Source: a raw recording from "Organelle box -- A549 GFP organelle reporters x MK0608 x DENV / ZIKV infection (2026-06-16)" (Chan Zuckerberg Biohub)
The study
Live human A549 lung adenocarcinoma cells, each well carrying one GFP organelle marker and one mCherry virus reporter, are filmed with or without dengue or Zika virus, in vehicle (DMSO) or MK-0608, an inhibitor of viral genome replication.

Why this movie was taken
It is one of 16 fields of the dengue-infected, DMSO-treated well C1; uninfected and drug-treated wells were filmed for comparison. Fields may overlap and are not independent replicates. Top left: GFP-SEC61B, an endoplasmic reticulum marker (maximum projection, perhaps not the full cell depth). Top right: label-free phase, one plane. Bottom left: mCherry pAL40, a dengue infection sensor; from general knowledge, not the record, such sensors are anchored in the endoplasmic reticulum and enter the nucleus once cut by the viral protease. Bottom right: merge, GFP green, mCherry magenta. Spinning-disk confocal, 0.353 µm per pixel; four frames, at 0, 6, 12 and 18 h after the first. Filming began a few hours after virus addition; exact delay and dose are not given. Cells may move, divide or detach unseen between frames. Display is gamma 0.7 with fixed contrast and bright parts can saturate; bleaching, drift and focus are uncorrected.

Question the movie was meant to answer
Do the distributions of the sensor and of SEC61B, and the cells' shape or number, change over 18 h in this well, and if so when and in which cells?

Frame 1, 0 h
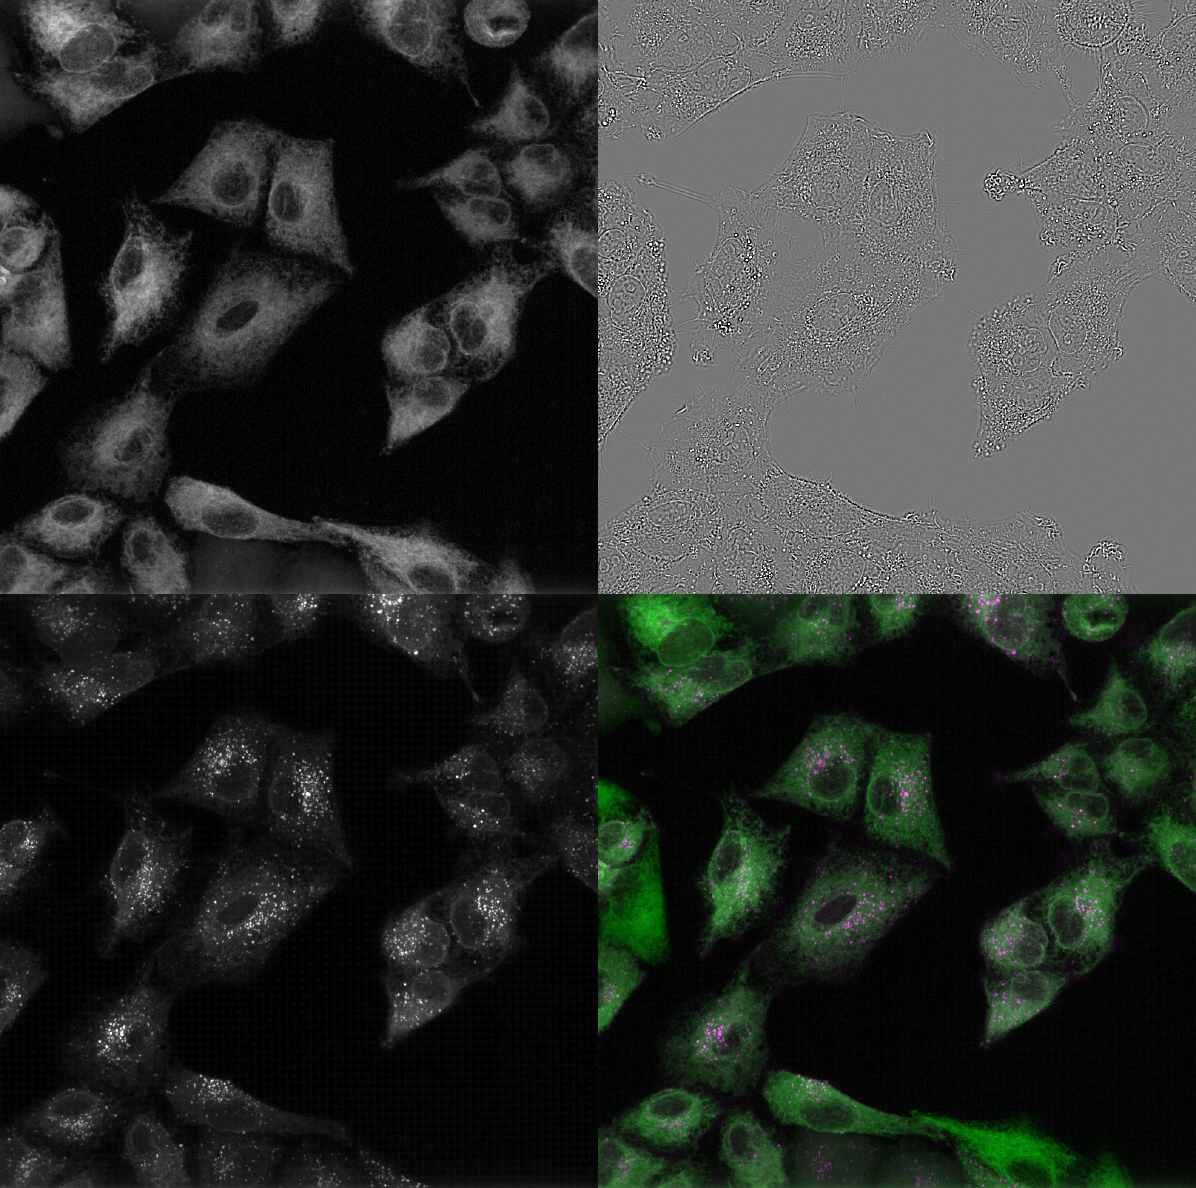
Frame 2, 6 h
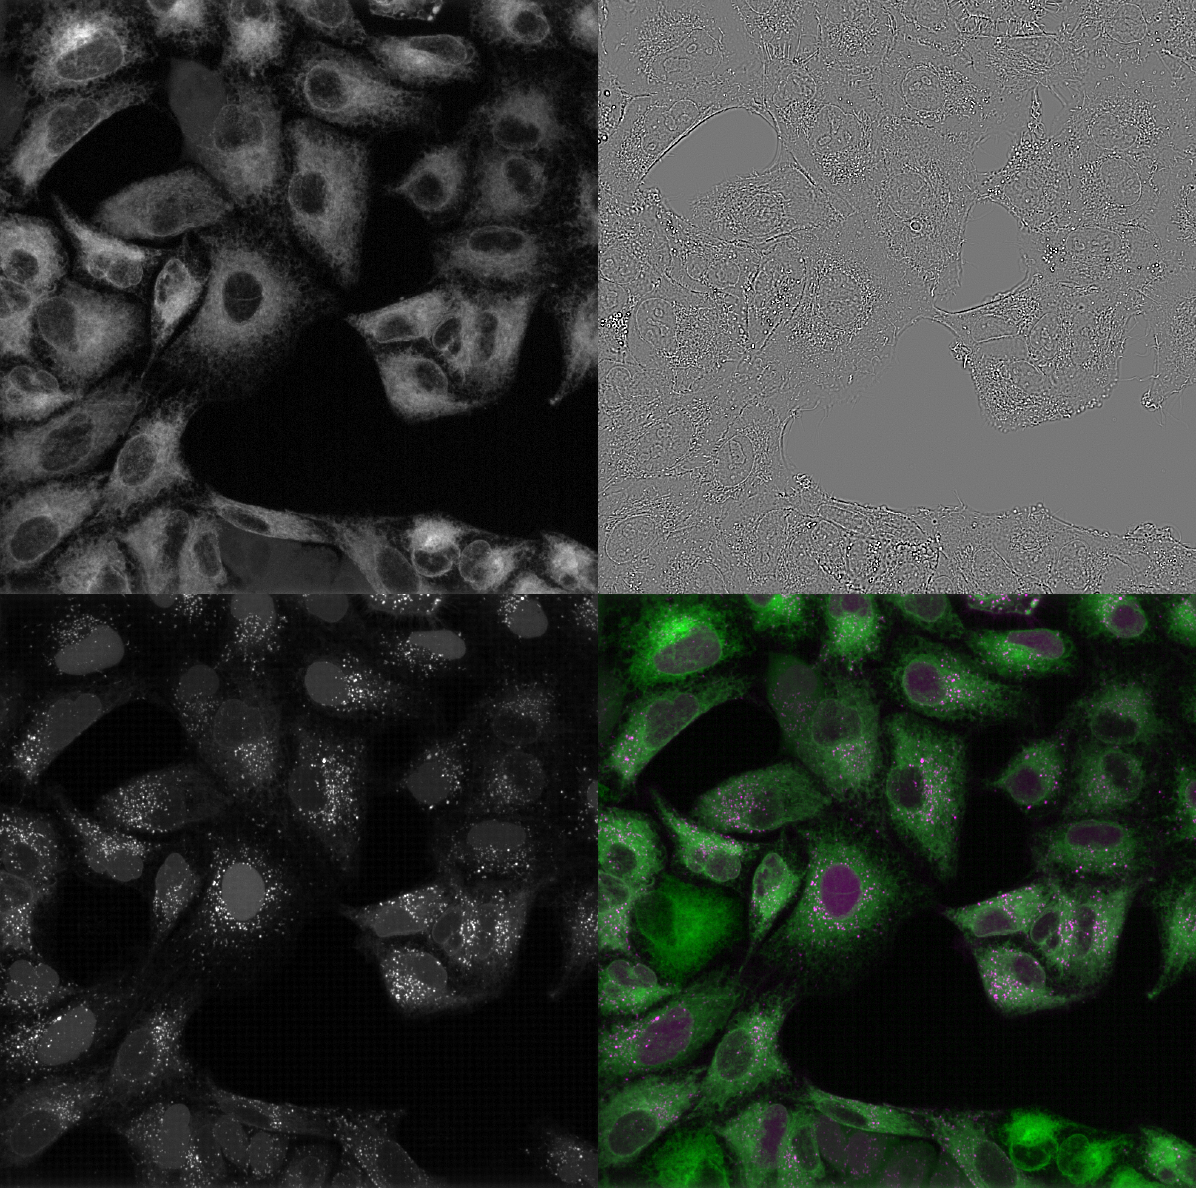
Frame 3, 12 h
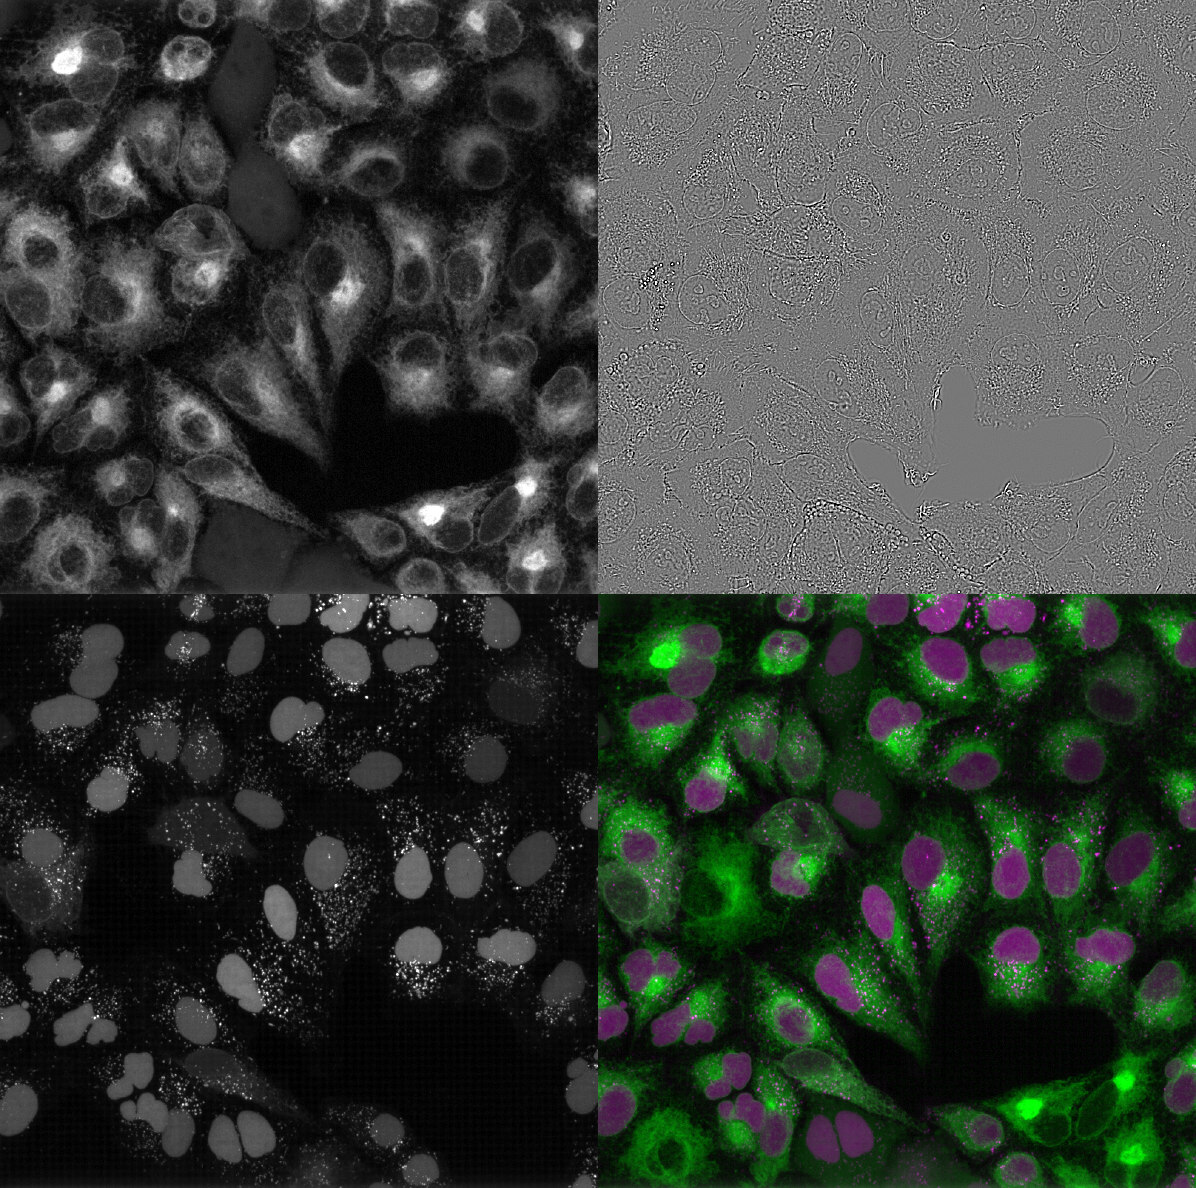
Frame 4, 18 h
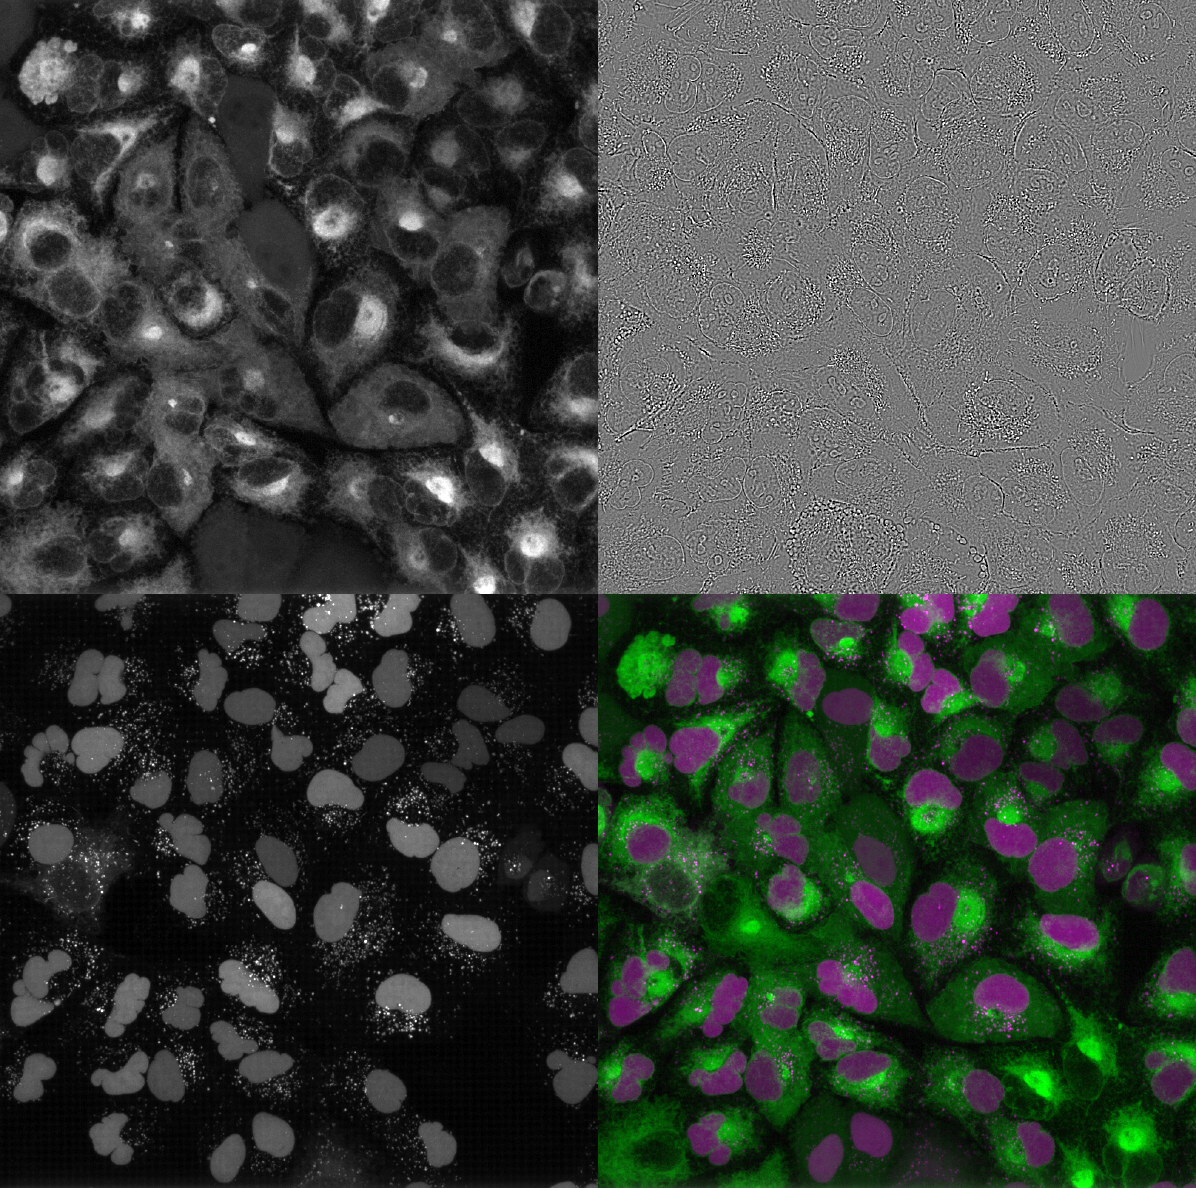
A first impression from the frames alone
A smooth, mesh-free SEC61B state appears late in adjoining infected cells while their nuclei still exclude GFP. Frames: at 18 h neighbouring cells with sensor-filled nuclei show even SEC61B out to their edges, some with a small dense remnant; this is not widespread at 12 h, when masses plus a peripheral mesh dominate. Knowledge: free GFP should enter nuclei, so dark nuclei argue against simple release of GFP from its anchor. Inference: the ER may have broken into fine vesicles or become very dense sheets or tubules, as a late stage or as an alternative to the juxtanuclear mass. The grouping of these cells could mean shared timing, shared ancestry, shared flat shape or fusion. Flat, fairly smooth cells in uninfected fields lower confidence.

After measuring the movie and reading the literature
Few infected cells may re-spread clumped ER
Most dengue-infected cells keep the bright clump of endoplasmic reticulum beside the nucleus, but a few appear to lose it by 18 hours and spread the marker evenly, no more smoothly than flat uninfected cells do, and cell identity across the 6-hour gap is uncertain.

The tests that would settle this finding cannot be run on these files: identity needs imaging every 10-20 minutes, ER structure needs single high-resolution planes or electron microscopy, and fusion needs a membrane marker. The tests that could be run went partly against it.

At 18 h some dengue-infected cells do look different. Most have a bright SEC61B mass beside the nucleus and a thin mesh outside; roughly nine in this field show even signal to a sharp border, several with a small bright remnant, and their nuclei hold the sensor.

Smoothness itself is ordinary. Flat uninfected cells and a large drug-treated-well cell have the same texture (0.084-0.093 against 0.088-0.090), and flat patches are commoner in control fields. Texture also exceeds that of evenly filled dim cells, so "mesh-free" probably means unresolved ER. One such cell already exists at 12 h in a sibling field.

What remains is a possible change within cells. In three cells picked by eye, the concentrated share of GFP fell from 0.58 to 0.05, 0.39 to 0.11 and 0.37 to 0.08. But an unselected match of nuclei in three fields found such a loss in only 5 of 49 cells that had a bright ER zone at 12 h, or 3 of 37 with secure matches; 41 of 49 kept it. One of the five pairs looks wrong, the gap-cell match is ambiguous, and the right-hand cell was not scored. Since a third of this field's nuclei at 18 h lack a bright zone, mispairing alone could give its 3 of 14. The central cell is the securest, yet its total GFP fell by a third and its area did not grow, so a mass leaving the projected slab is possible.

The nuclear rim weakens but stays and GFP is mostly kept out of nuclei, which argues against simple release from the membrane, though one of two measures disagrees for the central cell. Vesicles, sheets and dense tubules cannot be told apart. The grouping of cells is seen; its cause is untested.

Sibling fields of the same well show similar cells. Two uninfected fields and one drug-treated field show smooth cells but, by unblinded eye, none with a single compact remnant; matched tracking was not possible in uninfected fields.

No paper accompanies the archive. The nearest I opened describes Zika gathering ER beside the nucleus and infers an irreversible trend. Most cells here fit that. Only the possible minority that reverses would be new, and it remains a lead.

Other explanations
1. Flat cells with ordinary ER that never formed a strong mass, paired wrongly across 6 h (about 0.35). For: same texture in controls, more flat patches there, low loss rate within reach of mismatching, gap-cell match ambiguous. Against: compact remnants not seen by eye in controls; central pair unambiguous.
2. ER broken into fine vesicles, late or dying stage (about 0.08). For: smooth to the edge, weaker rim. Against: rim remains, cells spread. Not resolvable here.
3. GFP-SEC61B released into the cytosol (about 0.07). Against: nuclei mostly exclude GFP. For: angular ratio 1.07 in the central cell. A cytosol-retained fragment is not excluded.
4. Projection or depth effect (about 0.1): a mass moving out of the projected slab, or thinning, would lower the peak. Against: summed GFP did not fall in two of three cells, though it fell 34% in the central cell, the most securely matched one.
5. Fusion, for the grouping only (not excluded): centre-left borders are hard to see; the gap and right-hand cells have their own borders. No membrane marker.
6. Bleaching, focus or saturation: unlikely, since neighbours in the same frame keep mesh and masses; saturation at most 0.24%.

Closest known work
Nearest: PMC10754076 (opened, passages read): ZIKV in HeLa; ER clusters grow, merge and converge into large perinuclear compartments while the remaining network gets sparser; division was hardly observed, "implying the irreversible trend of ER centralization". Same: the mass-plus-sparse-mesh state, and persistence in most cells here. Differs: the passages read report no return of an established main mass to an even distribution; that possible minority is all that is left as new.
PMC9640912 (opened, passages read): DENV in U2OS, nuclear protease reporter rises with perinuclear ER intensity. Same type of sensor; the passages report only increase.
PMC7708840 (opened, passages read): fixed ZIKV-infected U87, Sec61β-GFP STED, dense central tubular matrix; no time course.
PMC6314542 (opening only): dense tubules mistaken for sheets in conventional light microscopy.
PMC3366941 (opening only): early ER rearrangement in DENV.

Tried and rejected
Texture maps and flat-patch counts do not mark infected smooth cells; controls score more flat area.
Edge fall-off rays overlapped across groups and the run stopped early; not used.
Selecting three cells by eye overstated how general the change is: the unselected matching found it in 5 of 49.
Searches on fusion, ER fragmentation and compartment dispersal found no match among titles and openings returned.
Needed but not possible here: 10-20 min imaging for identity; the same matching in uninfected wells; single planes or EM for ER structure; a membrane marker for fusion; blind scoring of all 16 fields.

